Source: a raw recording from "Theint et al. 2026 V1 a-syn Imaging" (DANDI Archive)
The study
Lewy body dementias involve alpha-synuclein aggregates in cortical neurons and impaired visual perception. The authors inject primary visual cortex (V1) of Thy1-jRGECO1a mice with alpha-synuclein pre-formed fibrils, which seed aggregates, or a control solution, and image the awake mice through a cranial window over the following months.

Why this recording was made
It is one of many sessions, with gratings or a black screen, collected to compare activity. Mouse 600, awake and head-fixed, is filmed in upper-layer V1 5 months after injection; which injection is not stated. jRGECO1a brightens when neurons and their processes fire; it does not report aggregates. Left: fluorescence. Right: dF/F of the same field against each pixel's 30th percentile, 0% black to +72% white; its faint flickering grain is photon noise. By protocol, gratings in one of 8 directions appear to the opposite eye for 1 s, with 3 s of gray screen between; onsets and directions are not in the file. The clip is a 59.6 s excerpt (raw frames 396-995 of 1500), 4 raw frames averaged per frame (0.4 s), aligned and smoothed; pixels 1.1 µm. Motion in depth and bleaching are uncorrected.

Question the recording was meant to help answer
How does cortical alpha-synuclein pathology affect visually evoked neuronal activity in V1?

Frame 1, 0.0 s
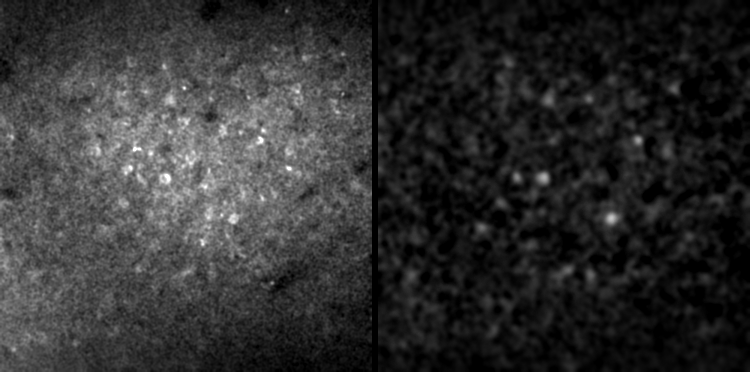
This is upper-layer V1 of an awake mouse, where Thy1-driven jRGECO1a labels mainly excitatory pyramidal neurons. Their spikes open voltage-gated calcium channels, and the sensor brightens as it binds the calcium, outlasting the spikes by some hundreds of milliseconds. The sensor stays largely out of the nucleus, so some somata appear as rings about 10-15 µm across. They sit in a haze of dendrites and axons too fine to resolve, and the dark gaps and streaks are probably blood vessels, which lack sensor.

In mouse V1 generally, a neuron fires to a limited range of grating directions, so each stimulus should recruit a small subset. The study asks whether seeded alpha-synuclein, which can disturb synapses and excitability, changes that recruitment. This animal's injection is unknown and aggregates are invisible here, so activity alone cannot assign it to a group.

At this moment the network is sparsely active. Two ring-shaped somata in the central field stand clearly above their own baselines, a few smaller spots are weakly raised, and most of the tissue is near baseline. Several compact spots that are bright in raw fluorescence show little dF/F, so their brightness probably reflects sensor content or high resting calcium. The excerpt starts mid-session, so these two cells may be responding to a grating, firing spontaneously, or decaying from earlier spikes.

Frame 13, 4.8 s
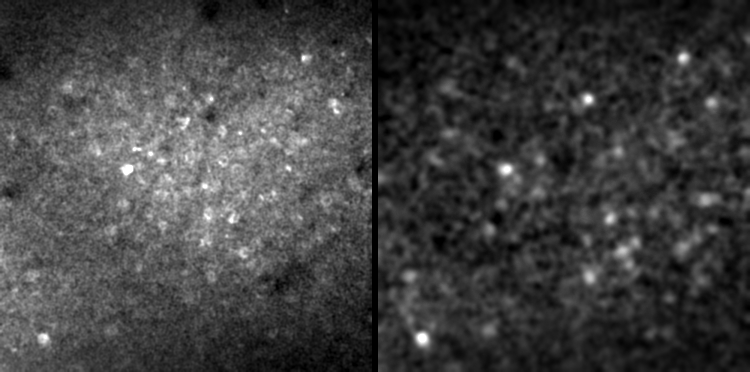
The network hands activity from one small set of neurons to another, falls quiet, then recruits a broader set. Both somata that led at the start are below half by 0.8 s and near baseline by 1.2 s, so their calcium was cleared quickly. A neuron near the upper right edge peaks at 1.2-1.6 s, when most other cells are quiet, then fades over about 2 s. In Thy1-jRGECO1a mice the sensor half-decays in under 0.2 s (PMC6181368), so its spiking probably tapered rather than stopped, and it brightens again from 4.0 s. Different cells on the right side follow between 2.4 and 4.0 s.

At 3.6 s somata and neuropil are low together, the diffuse signal about 10% under its usual level. By 4.4-4.8 s the neuropil is up to 10% above it and scattered somata are raised together, including a lower-left corner cell that was silent at 4.0 s. That points to shared drive onto many cells and their processes, probably a grating or an arousal- or movement-related burst. One left-central soma is active at 0.8 s and again at 4.4-4.8 s, matching the 4 s stimulus cycle, but a single repeat proves little.

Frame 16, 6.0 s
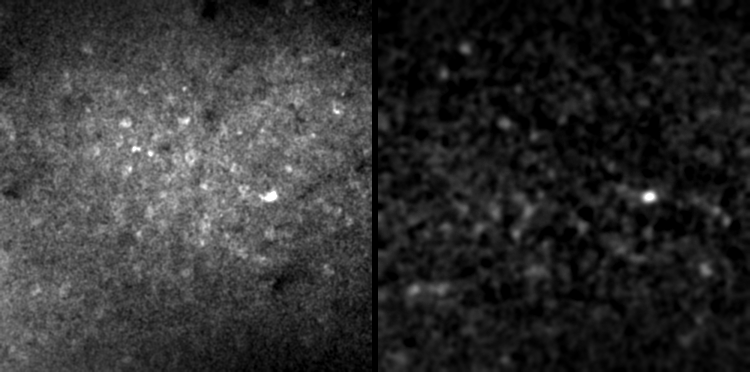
The shared activation lasts little more than a second, then firing narrows to a few neurons. Individual cells leave it at different times: the lower-left corner cell and the left-central soma are dimmer at 5.2 s and low by 5.6 s, a decay that fits a brief burst followed by calcium clearance. The different timing of the next cells suggests they have their own drive: a soma below centre leads at 5.2 s, then one right of centre jumps from near baseline at 5.2 s to the top of the dF/F scale at 5.6 s and stays there at 6.0 s. In a fast sensor, a signal held that high for 0.4 s suggests it was still firing.

The neuropil dips at 5.2 s, returns fully at 5.6 s to its 4.8 s level, about 10% above usual, and settles near its usual level by 6.0 s. This is longer than an onset-only response and fits a 1 s grating that recruits successive cells, though a short arousal or movement burst remains equally plausible.

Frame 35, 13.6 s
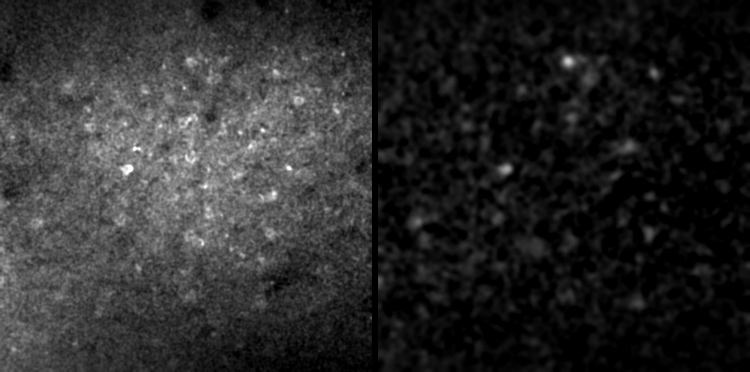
Neurons that fired earlier are recruited again in overlapping combinations, with two brief network-wide lulls between. The right-of-centre soma stays high until about 8.0 s, some 2.4 s after it jumped, so it probably fired repeatedly. A close neighbour, a right-edge soma and scattered others are active with it. By 8.4 s the right-of-centre cell is near baseline, the right-edge cell persists and a left-of-centre soma has joined.

At 9.6-10.0 s the neuropil drops by about 11% and almost no soma stands out. The resting cell pattern stays sharp and bright unresponsive puncta keep their full contrast, which light loss or a focal shift would have reduced. This is probably a real fall in calcium across many processes.

The right-of-centre cell fires again at 10.4-10.8 s. The left-of-centre, right-of-centre and right-edge somata are strongly active together at 12.4 s, suggesting shared input or coupling. The left-of-centre cell stays bright through a second lull at 13.2 s and, dimmer, at 13.6 s, when a soma near the top edge is active. Its bouts now begin at 0.8, 4.4, 8.0 and 12.4 s, which modestly favours grating drive; the right-of-centre cell keeps no such interval.

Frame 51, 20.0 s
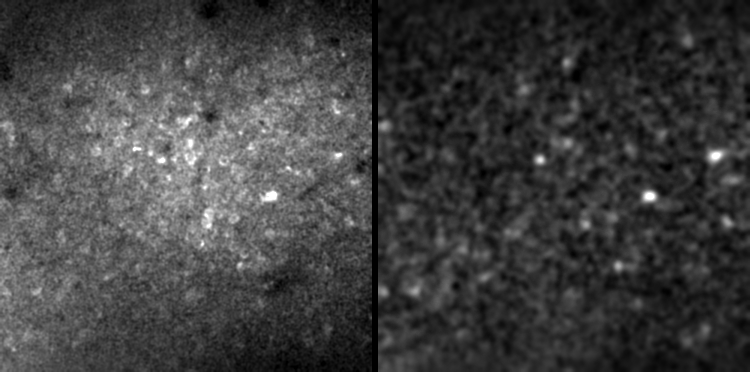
The network continues as a relay of small subsets, pauses, and then a few cells fire strongly together. As the top-edge and left-of-centre somata settle, a lower-right soma is raised at 14.8-15.6 s, joined from 15.2 s by a neuron above right of centre. The left-of-centre cell fires again at 16.4 s, about 4 s after its last bout, with weaker activity in the right-of-centre cell. At 16.8 s a ring-shaped soma below centre leads.

From 17.2 to 18.0 s the neuropil is about 13% low and the active cells fall silent. Fixed puncta again keep their contrast and the resting cells their pattern, so a pause in shared activity is likelier than movement or light loss. One lower-left cell brightens alone at 18.0 s, as expected of genuine firing.

A soma near the top is strongly active at 18.4 s, and by 18.8 s the below-centre soma is active again with a right-edge cell. At 20.0 s a different right-edge soma and the familiar right-of-centre soma are very bright, with a left-central cell and diffuse neuropil also raised. Coincident firing suggests shared input. The right-of-centre cell's activity at 12.4, 16.4 and 20.0 s fits the stimulus cycle, though its earlier bouts did not.

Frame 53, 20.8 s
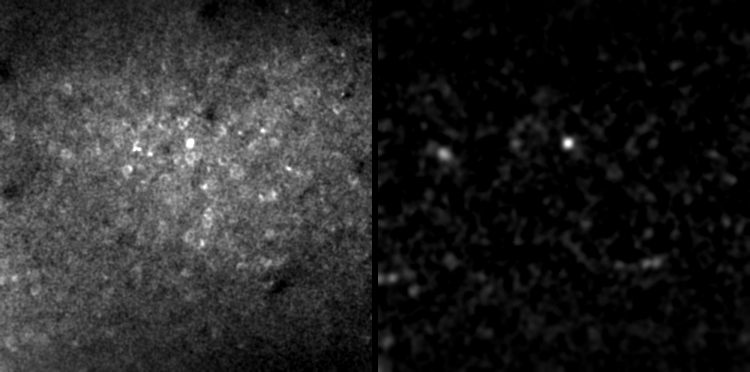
The active set turns over within 0.8 s, and firing narrows to a central soma and a weaker one on the left. The right-of-centre and right-edge cells dim sharply by 20.4 s and are near baseline at 20.8 s, probably as spiking stops and calcium is cleared. The central soma, only weakly raised at 20.0 s, climbs at 20.4 s and stands out strongly at 20.8 s, even as the shared neuropil signal fades from about 9% above its usual level to slightly below it. The central cell therefore has drive of its own, as does the left soma.

A ring-shaped soma below the right-of-centre cell is moderately raised at 19.6 s, bright at 20.4 s and nearly back to baseline at 20.8 s. A loss within 0.4 s is well within reach of this sensor, which half-decays in under 0.2 s in Thy1-jRGECO1a mice (PMC6181368), and the resting cells keep their pattern, so this too is probably a short burst. A faint curved band beside the nearby vessel-like streak could be active processes or a small local vessel displacement.

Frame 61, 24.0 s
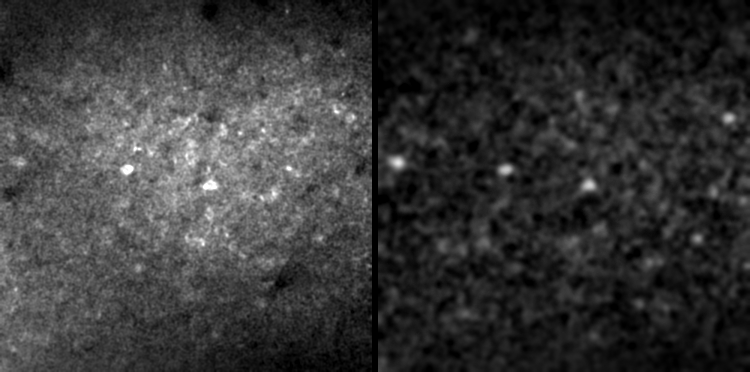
The network passes through another shared lull and then recruits a new, changing subset of cells. From 21.2 to 22.0 s the neuropil is about 8-13% low and almost no soma is active, while ring-shaped resting somata stay recognisable and unresponsive puncta keep their contrast. That favours a real pause in shared activity over light loss or motion. The central soma dims with the field but still stands out from its surroundings at 21.2 s, so it probably fired into the lull before its calcium cleared.

As the field recovers, firing re-forms in stages. A left-of-centre soma and one below centre are raised at 22.8 s. At 23.6 s the below-centre cell is brighter, joined by an upper-right soma and two near the centre. By 24.0 s these have faded, while a left-edge soma, a different central one and a right-edge cell are bright, the left-of-centre soma is stronger and the neuropil is higher. The resting cells are unchanged and the sensor is fast enough for cells to swap within 0.4 s, so the handover is probably neural. The lull follows the 20.0 s activation by about a second, as the one at 13.2 s followed the joint firing at 12.4 s.

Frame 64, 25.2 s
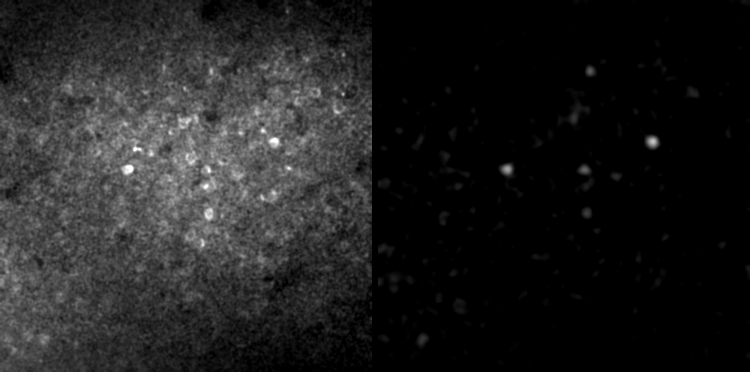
Two neurons, one left of centre and one above right of centre, now fire strongly together. The left cell, already raised at 24.0 s, reaches the top of the dF/F scale by 24.4 s, just as the right cell jumps from near baseline. Weaker activation of a below-centre soma and the lower-left corner cell, with neuropil about 10% above its usual level, suggests shared input. The left-of-centre and lower-left corner cells were also active together at 4.4-4.8 s, so they may share a preferred stimulus.

The left soma stays at the top of the scale at 24.8 s, then dims, while the right soma dims sooner but holds its level at 25.2 s. In a sensor this fast, that suggests some continued spiking, with different timing in each cell.

By 25.2 s the neuropil has fallen to about 9% below usual, but the resting somata and puncta are unchanged, so this is likelier a drop in shared activity than a depth shift or light loss. The left-edge, central and right-edge cells seen at 24.0 s had faded by 24.4 s, in keeping with brief bursts. Shared recruitment followed by a shared fall fits a grating and its aftermath, or arousal.

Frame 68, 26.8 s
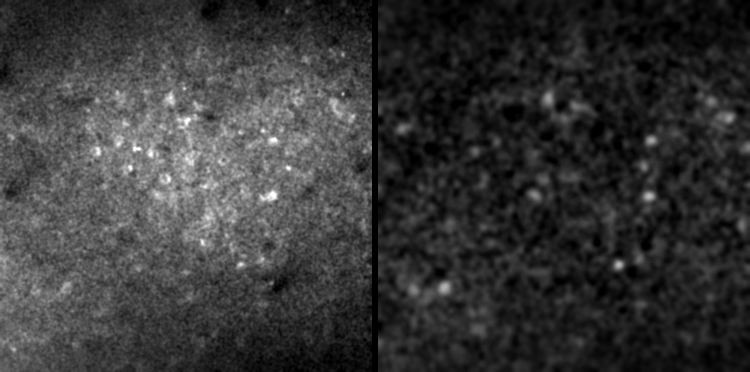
The above-right-of-centre neuron fires again as its left-of-centre partner stays quiet, so the two do not remain coupled. At 25.6 s the neuropil reaches its lowest level so far, about 16% below usual, and both cells lose their strong signal. Puncta contrast and the pattern of resting cells hold, so the lull is probably a real pause in shared activity. The left soma stays near baseline or only weakly raised, consistent with spiking having stopped and calcium clearing. The right soma rebounds at 26.0 s while most of the field is still low, then reaches the top of the dF/F scale at 26.4 s. Its near-complete loss and return within 0.8 s fit a pause and a fresh burst in a fast sensor.

By 26.8 s that soma has dimmed, and a scattered set is raised, including lower-left cells, a right-of-centre soma and cells near the upper right edge, with neuropil about 5% above usual. The bright puncta remain in place, so a depth shift cannot explain most of this set; shared input, visual or arousal-related, probably recruits it.

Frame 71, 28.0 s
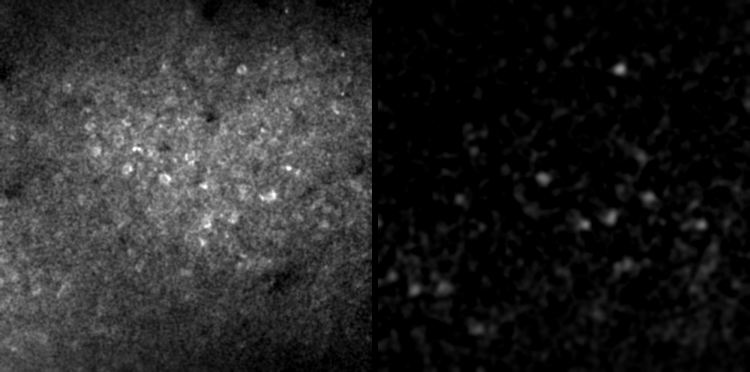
Firing passes in sequence through a few neurons, each rising and fading on its own time course. The lower-left cell, already raised at 26.8 s, peaks at 27.2 s and then fades over about 0.8 s, slower than the sensor's own decay, so its firing probably tapered. A soma right of and below the centre climbs from near baseline to strongly active at 27.2 s and peaks at 27.6 s as the surrounding tissue dims, so it probably fired too. By 28.0 s it is fading.

A ring-shaped soma near the top appears at 27.6 s and persists at 28.0 s, while resting cells elsewhere are unchanged, so it is probably another independent burst. By 28.0 s the neuropil is about 4% below its usual level, a mild decline in shared activity compared with the lull at 25.6 s. A central soma and several others remain weakly raised. These staggered peaks show no common onset that could mark a grating, and may be activity of the gray-screen interval.

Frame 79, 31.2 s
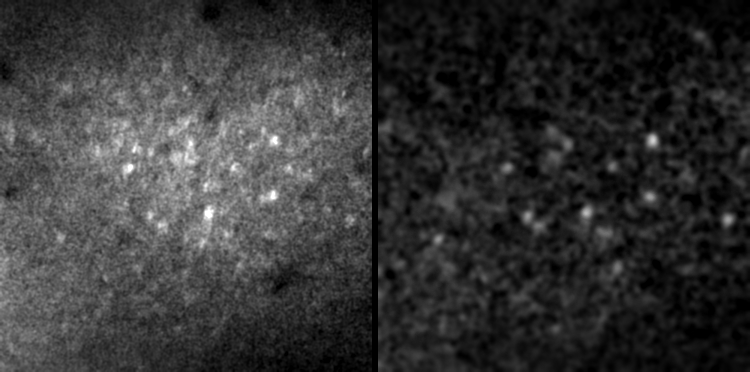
The left-of-centre neuron and a soma below centre fire strongly together, then activity disperses among weaker cells. The left neuron jumps from near baseline at 28.0 s to the top of the dF/F scale at 28.4 s while neuropil is not raised, and is still there at 29.2 s, suggesting sustained or repeated spiking. By 29.6 s both cells are weak though the neuropil has not fallen, so their decline is their own; spiking probably stopped.

This left neuron has now begun bouts near 0.8, 4.4, 8.0, 12.4, 16.4, 24.0 and 28.4 s, almost always within 0.8 s of a multiple of 4 s. That favours drive locked to the gratings, with 20 s a cycle in which it stayed quiet, as a direction-tuned cell would for some stimuli.

A ring-shaped neighbour of the below-centre cell leads at 30.0 s, while the right-of-centre soma stays modestly raised from 29.6 s onward. At 31.2 s an above-right soma brightens abruptly, as does the soma adjoining the earlier below-centre cell, but fine structure smears across the field, so brief tissue motion may distort this last set.

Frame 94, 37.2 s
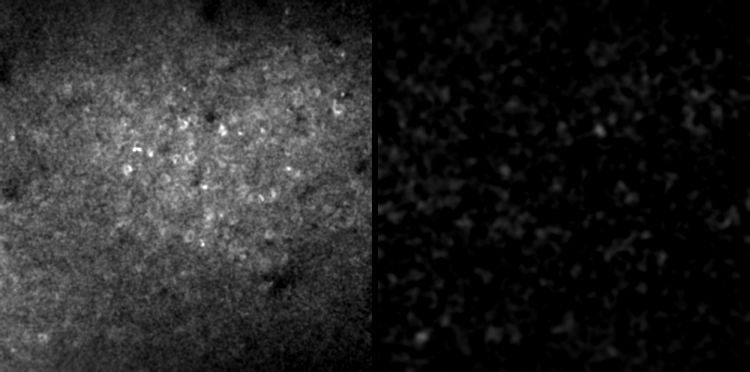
The right-of-centre neuron fires in two separate bouts, each with a right-edge partner, before the network falls nearly quiet. Modestly raised at 31.2 s, it reaches the top of the dF/F scale at 32.0 s with a right-edge soma, then is near baseline at 33.2 s. A different cell below right of centre is by then brightest and stays strongly active from 32.4 to 34.4 s, about 2 s, so it probably spiked repeatedly. Some tissue motion around 32.8-33.2 s adds uncertainty to weaker changes.

The right-of-centre neuron rises again at 34.4 s and is very bright at 34.8-35.2 s with a nearby neuron. By 36.0 s that neighbour is near baseline, while the right-edge soma, also raised at 35.2 s, stays bright. Their repeated pairing suggests shared input, but the roughly 3 s between bouts does not clearly match the stimulus cycle.

At 36.4 s the left-of-centre and lower-left corner cells fire together, as they did near 4.8 and 24.4 s, with a central partner. By 37.2 s nearly every soma has fallen silent, while the neuropil is only about 4% below its usual level and the resting cells are unchanged, so most of this is probably firing that stopped.

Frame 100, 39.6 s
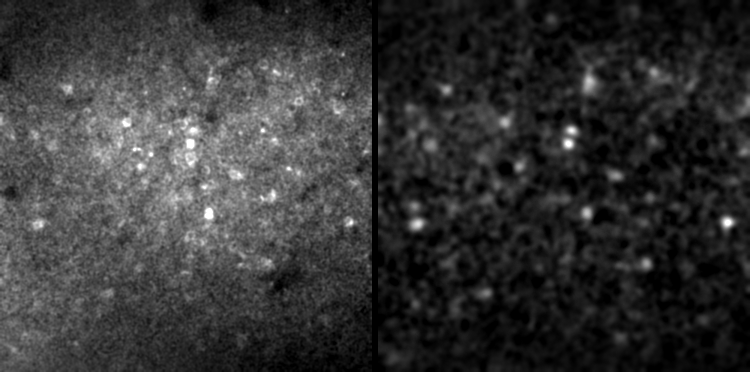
The network leaves the lull through a few weakly active cells, then recruits a broad set almost together. A lower-left neuron peaks at 38.0 s and fades over about 0.8 s, as its burst tapers. Future members of the set, including a central soma, are slightly raised at 38.8 s. By 39.2 s the central soma is at the top of the scale, with strong left-edge, right-edge, below-centre and right-of-centre cells and higher neuropil.

At 39.6 s a soma adjoining the central one is brighter, another near the top joins, and several right-of-centre cells fade. Shared excitation with cell-specific durations probably explains this; the resting cells and compact spots keep their places.

A direction-tuned neuron need not respond on every 4 s cycle, so the population is the better test. Joint activity or raised neuropil near 4.8, 8.4, 12.4, 20.0, 24.4, 32.0, 36.0 and 39.6 s recurs close to multiples of 4 s, which favours gratings as the shared drive. Arousal evoked by each stimulus could contribute, and the onsets themselves are unknown.

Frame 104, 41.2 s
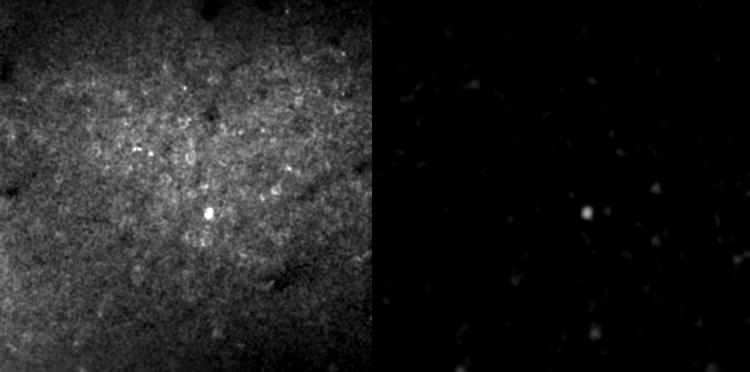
The broadly recruited set shuts down and activity narrows to the below-centre neuron. The left-edge and right-edge cells that were bright at 39.6 s are weaker at 40.0 s and near baseline by 40.4 s, as expected if spiking stopped and calcium was cleared. The below-centre soma nearly loses its signal at 40.0 s and the lower central soma weakens, then both return at 40.4 s. Neighbouring resting rings stay in focus throughout, so this is probably a pause followed by new firing, which the fast sensor can resolve.

The central soma then fades. The below-centre cell climbs to the top of the dF/F scale at 40.8 s while its surroundings stay dark, so it probably fired a fresh burst, and its calcium is still raised at 41.2 s despite another shared lull.

Lulls near 9.6, 13.2, 17.6, 21.2, 25.6, 33.2, 37.2 and 41.2 s recur about 1-2 s after multiples of 4 s. In the deep ones the fall scales with local tissue brightness, unlike stray screen light, and spares unresponsive puncta, unlike laser loss. A network pause after each visual response is a plausible cause, with inhibition or falling arousal as candidates.

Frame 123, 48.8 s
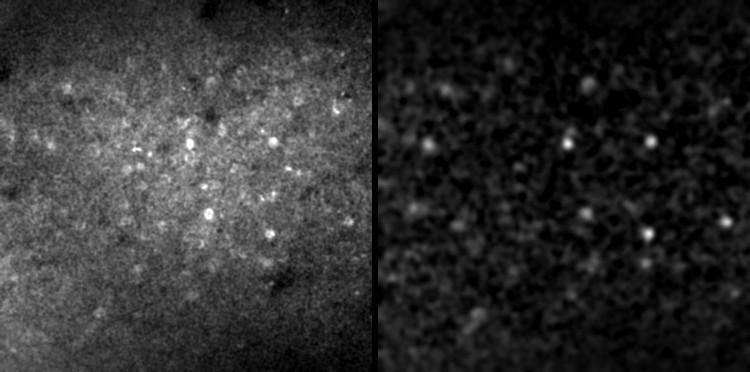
The network stays almost silent for about 2 s, fires through single cells and small groups, then recruits a broad set. The below-centre neuron is near baseline by 42.4 s, as expected if its burst ended, and the neuropil remains 10-13% low until 42.8 s, the longest lull so far. Neuropil has recovered by 43.6 s without any strongly active soma, so shared input to processes can return before it drives these cells to fire strongly.

A left-of-centre neuron is strongly active almost alone at 44.4-44.8 s, again just after a multiple of 4 s. A central soma fires at 45.6 s. By 46.4 s two lower-right neighbours lead and the below-centre cell is active again. At 47.6 s only one of the pair stays bright, so they probably share input but differ in spiking duration.

At 48.4-48.8 s a largely different set, including central, above-right, right-edge and left somata, is active with little rise in neuropil. Shared, selective drive is plausible. These events at 44.4 and 48.4 s keep to the 4 s series, but the first recruits a single strong cell, so if a grating arrived then the response was unusually narrow.

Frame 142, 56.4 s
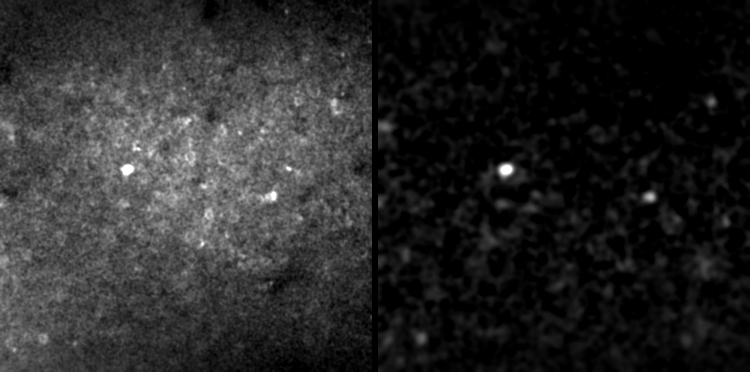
Activity passes through successive sets, builds to a broad activation, disappears in another shared lull, then returns through single cells. At 50.0 s only the above-right soma clearly persists, while different central, upper-right and lower-right cells have joined. By 51.2 s most of these have faded, and the below-centre neuron reaches the top of the dF/F scale with its ring-shaped neighbour. Central, left-edge and right-edge somata follow at 51.6-52.0 s as the neuropil climbs to about 8% above usual, so many cells and processes share this drive.

From 52.8 to 53.6 s somata and neuropil fall, the neuropil to about 16% below usual, while unresponsive puncta keep their contrast, so a real network pause is likely. The right-of-centre neuron is already raised at 54.0 s while the field is still dim, stays at its peak from 54.4 to 55.6 s and is weaker at 56.4 s, so it probably fired a genuine, prolonged bout. A left-of-centre soma then fires strongly.

That left-of-centre cell has now begun bouts near 0.8, 4.4, 8.0, 12.4, 16.4, 24.0, 28.4, 36.0, 44.4 and 56.0 s. Such clustering just after multiples of 4 s makes grating-locked drive likely for it, though the onsets remain unrecorded.

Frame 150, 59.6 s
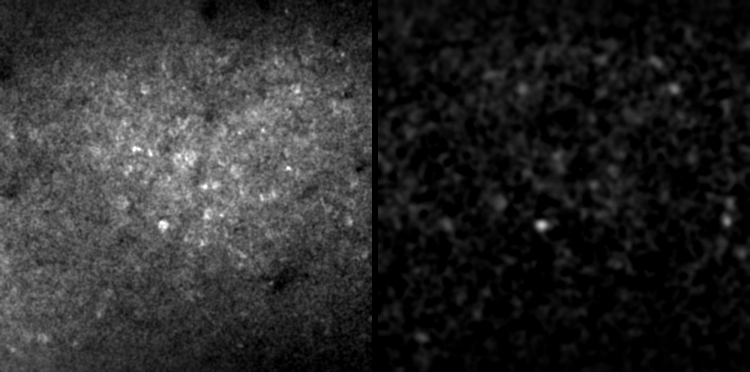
Two neurons active together now shut down on different schedules, and a new one fires as the clip ends. The left-of-centre soma holds the top of the dF/F scale through 56.8 s, then is weak at 57.6 s and near baseline by 58.0 s, as expected if spiking stopped and calcium was cleared. The lower-left corner cell fires only briefly, peaking at 56.8 s; it has again fired with the left-of-centre cell, as at 4.8, 24.4 and 36.4 s.

The right-of-centre soma stays raised until about 58.4 s, through a mild network-wide decline. More than 4 s of raised calcium far exceeds the sensor's decay and probably reflects repeated spiking. Beginning at 54.0 s, between expected stimulus times, and outlasting any single 1 s grating, it seems to follow internal drive more than the stimulus.

Neuropil stays about 6% low at 57.2-58.0 s and again at 59.2 s, shallower lulls than earlier ones. At 59.6 s it recovers and a soma below and left of centre brightens. Its ring was already faintly visible, favouring a fresh burst. Injection group remains unresolved.

